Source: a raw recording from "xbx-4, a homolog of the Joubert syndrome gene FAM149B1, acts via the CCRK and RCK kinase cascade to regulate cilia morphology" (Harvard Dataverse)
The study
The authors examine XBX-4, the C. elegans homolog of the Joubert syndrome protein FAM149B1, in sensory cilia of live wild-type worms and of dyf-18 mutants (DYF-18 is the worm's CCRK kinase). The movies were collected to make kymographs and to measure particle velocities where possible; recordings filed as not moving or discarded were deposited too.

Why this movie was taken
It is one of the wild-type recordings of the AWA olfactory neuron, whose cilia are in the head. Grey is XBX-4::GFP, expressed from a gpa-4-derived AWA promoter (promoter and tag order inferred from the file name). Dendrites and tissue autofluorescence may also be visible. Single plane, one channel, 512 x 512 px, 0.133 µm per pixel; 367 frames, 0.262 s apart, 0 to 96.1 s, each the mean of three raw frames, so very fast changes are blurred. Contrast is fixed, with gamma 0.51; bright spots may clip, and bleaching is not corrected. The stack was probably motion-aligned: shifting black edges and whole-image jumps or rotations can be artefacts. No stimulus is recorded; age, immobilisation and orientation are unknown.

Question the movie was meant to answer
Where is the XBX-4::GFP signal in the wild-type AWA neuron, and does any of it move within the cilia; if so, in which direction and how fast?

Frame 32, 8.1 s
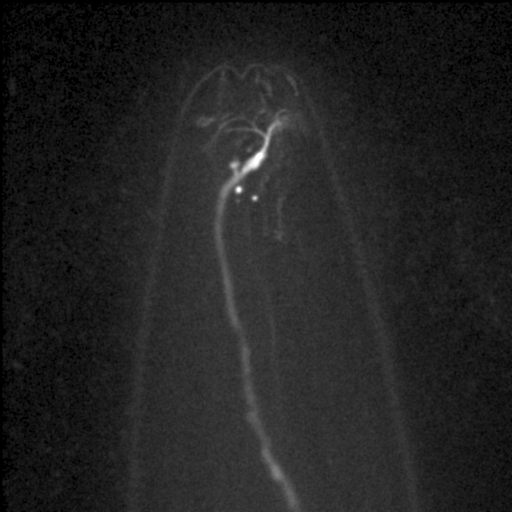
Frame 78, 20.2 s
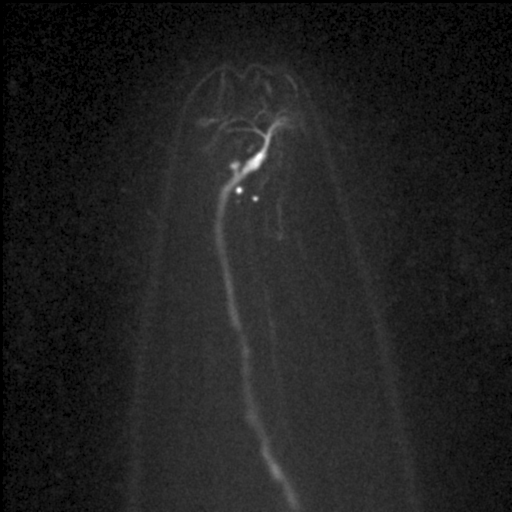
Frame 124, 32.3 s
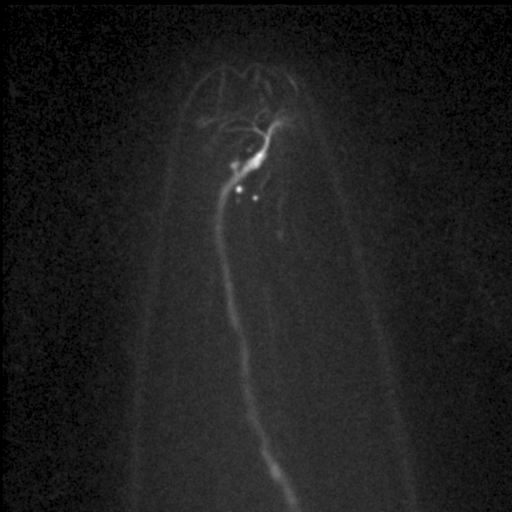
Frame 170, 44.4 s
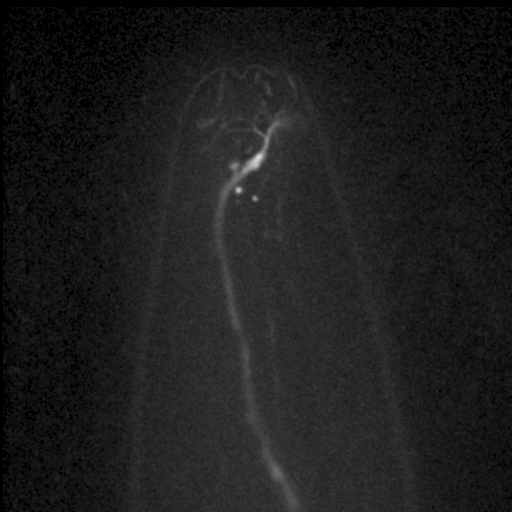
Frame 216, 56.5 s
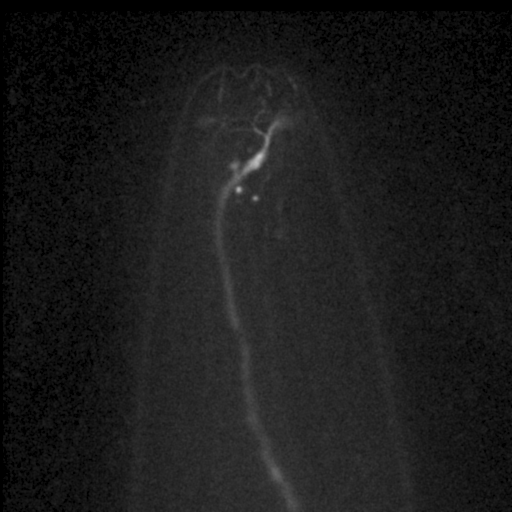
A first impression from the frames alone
A small fraction of XBX-4 leaves the ciliary base in discrete outward pulses while most of the pool stays put. In the frames, faint pulses leave the swelling and run outward along the stalk. They are clearest at about 8-12, 18-21, 62-66 and 88-92 s, at roughly 0.65-1 µm/s, and each is only about a tenth brighter than its surroundings. The base does not visibly empty. Known from other worm cilia: kinesin-2-driven IFT runs at about 0.5-1.3 µm/s. Inference: a Joubert-protein homolog usually thought of as a ciliary regulator is at least partly carried by, or with, IFT trains, on top of a steady pool that is either slowly exchanging or much larger than what is exported. The contact sheets are too sparse to show single pulses, so this rests on the earlier closely spaced frame comparisons.

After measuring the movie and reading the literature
Ciliopathy protein moves outward along one smell-neuron cilium
In one living worm, a tagged relative of a human Joubert-syndrome protein moves outward along a smell neuron's cilium in faint pulses at about 0.85 micrometres per second, a pace expected of the cilium's own transport system, though three other normal worms did not show it.

Sensory cilia are stocked by intraflagellar transport (IFT), trains hauled outward by kinesin-2. The question was whether XBX-4, the worm relative of a Joubert-syndrome protein, moves outward along the AWA cilium, as a first reader suspected from faint brightenings.

The limits come first. Of four wild-type AWA movies, one, this one, shows it. The tests that would identify the carrier (an IFT marker, kinesin-2 mutants, natural expression level) cannot be run on these files.

In this animal the movement is real. The stalk kymograph has slanted streaks that nearby tissue and dendrite lack. Brightness changes arrive at points 1.0, 1.5 and 2.0 µm further out after 1.05, 1.84 and 2.36 s, or 0.83-0.95 µm/s. Outward signal beats inward signal far beyond shuffled data, in all four quarters, with or without re-registration. Ten pulses stand out where about one is expected, six of them found by both pickings, and all four bouts the reader named are among them. Averaging and alignment could blur or shift the picture but not delay one point relative to the next.

Some measurements pull the other way. Correlations are modest. Speed fits drift upward in the outer stalk, where simultaneous flicker intrudes, and two or three of ten pulses fit too fast. Control lines can pass the shuffle test, so I rely on direction and delay. Inward traffic is neither shown nor excluded. The base keeps pace with the stalk, but falls from 9.1 to 7.0 times the dendrite, so a fully steady base is not established. 'Small fraction' is not measured: a smooth stream would be invisible.

Among other movies, dyf-18 animal 026 has striking tracks at 0.4-0.5 µm/s over the first 5 µm, and 041 shows slow tracks by eye. Three wild types show none, although injected pulses were usually recovered. Their cilia are poorly placed and some deposited recordings were set aside by the authors, but this does not turn negatives into support.

Carriage by or with IFT trains is the best explanation for this animal (about 78%), inferred from speed and direction. Train-independent transport and overexpression hitch-hiking remain open.

It is not new. The record says the authors made kymographs and measured velocities of XBX-4::GFP movement in AWA in both genotypes; the paper could not be opened. The nearest paper opened reports partial IFT-like motility of another Joubert homolog, ARL-13, at 0.65 µm/s. What is left is a lead, slower tracks without DYF-18, resting on one clear animal per genotype.

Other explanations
Focus change, flicker or motion (about 4%). For: simultaneous flicker is in every line. Against: delay grows with distance, direction is fixed, nearby lines are symmetric, no correlation with image shift.

Image handling (under 2%). Three-frame averaging smears a 0.85 µm/s pulse by about 0.22 µm and could not create a slope. Aliasing would need pulses spaced near the frame step; these are seconds apart. The authors' motion alignment shifts the whole image at once and cannot delay one point relative to the next; unregistered and re-registered results agree. Display gamma was inverted before measuring. Single-plane tilt would make true speed higher than measured.

Diffusive bursts from the bright base (about 6%). Against: delay is roughly linear in distance over 2 µm.

Vesicle or kinesin transport independent of IFT trains (about 10%). No marker, so not excluded.

Within the leading explanation: XBX-4 expressed under an AWA promoter might hitch-hike on trains when native protein would not. Not separable here.

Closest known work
Nearest opened: PMC3854969. Worm Joubert homolog ARL-13::GFP shows IFT-like motility, anterograde 0.65±0.09 µm/s (n = 16) in phasmid cilia, a proportion moving. Same: Joubert homolog, worm cilia, outward, partial, similar speed. Differs: membrane GTPase, channel cilia of young larvae. Left over: only the protein and the neuron, which the source record already covers.

PMC8692433 (source; tried, could not be opened): by its record measures this same movement.

PMC6682161 (opened): Tetrahymena LF4A, a kinase of the RCK family, is mostly immobile in cilia with rare particles at IFT velocity. Same: static pool plus small IFT-like fraction in this kinase pathway. Differs: the kinase, a ciliate.

PMC11593760 (opened): OSM-6 IFT in AWA measured on the proximal stalk by kymograph. Same cilium and method; canonical IFT protein; no AWA speed in the passages read.

PMC13126320 (opened) and PMC9391949 (opened): xbx-4 behaviour, and XBX-4 upstream of DYF-18; no movement in the passages read.

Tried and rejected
- Repeat in wild type: negative, 0 of 3; asymmetry scores 0.042, 0.032, -0.022, 0.038, 0.027 on five lines, all below their null p95. The injected pulses (10%, mean spacing about 4.5 s) may be more frequent than the real ones, so recovery of 17-20 of 20 is somewhat optimistic.
- Control lines in other movies sometimes pass the shuffle null: 077 control 0.133 inward (null p98 0.108), 061 control 0.152 outward (0.126). The slanted-line score alone is therefore not proof; asymmetry and delay are used.
- Inward traffic: not shown.
- Rhythmic release: autocorrelation only 0.14 at about 4 s.
- Side branches: streaks by eye on the shared root, branch score dominated by flicker, outward 0.236 against inward 0.193; not claimed.
- 026 beyond 5.9 µm: the first half gives 0.81, 0.99, 1.30 µm/s, but the second half gives 2.51, -4.00 (no direction) and 1.30, so distal acceleration is not claimed. Whole-line scoring there also gave no clean peak (-2.37) because tracks are curved. Outward assumes the bright swelling is the base.
- 041: first automated fit failed (NaN); in the repeat 10 of 12 local fits are motion-dominated and 2 give 0.19 and 0.44 µm/s.

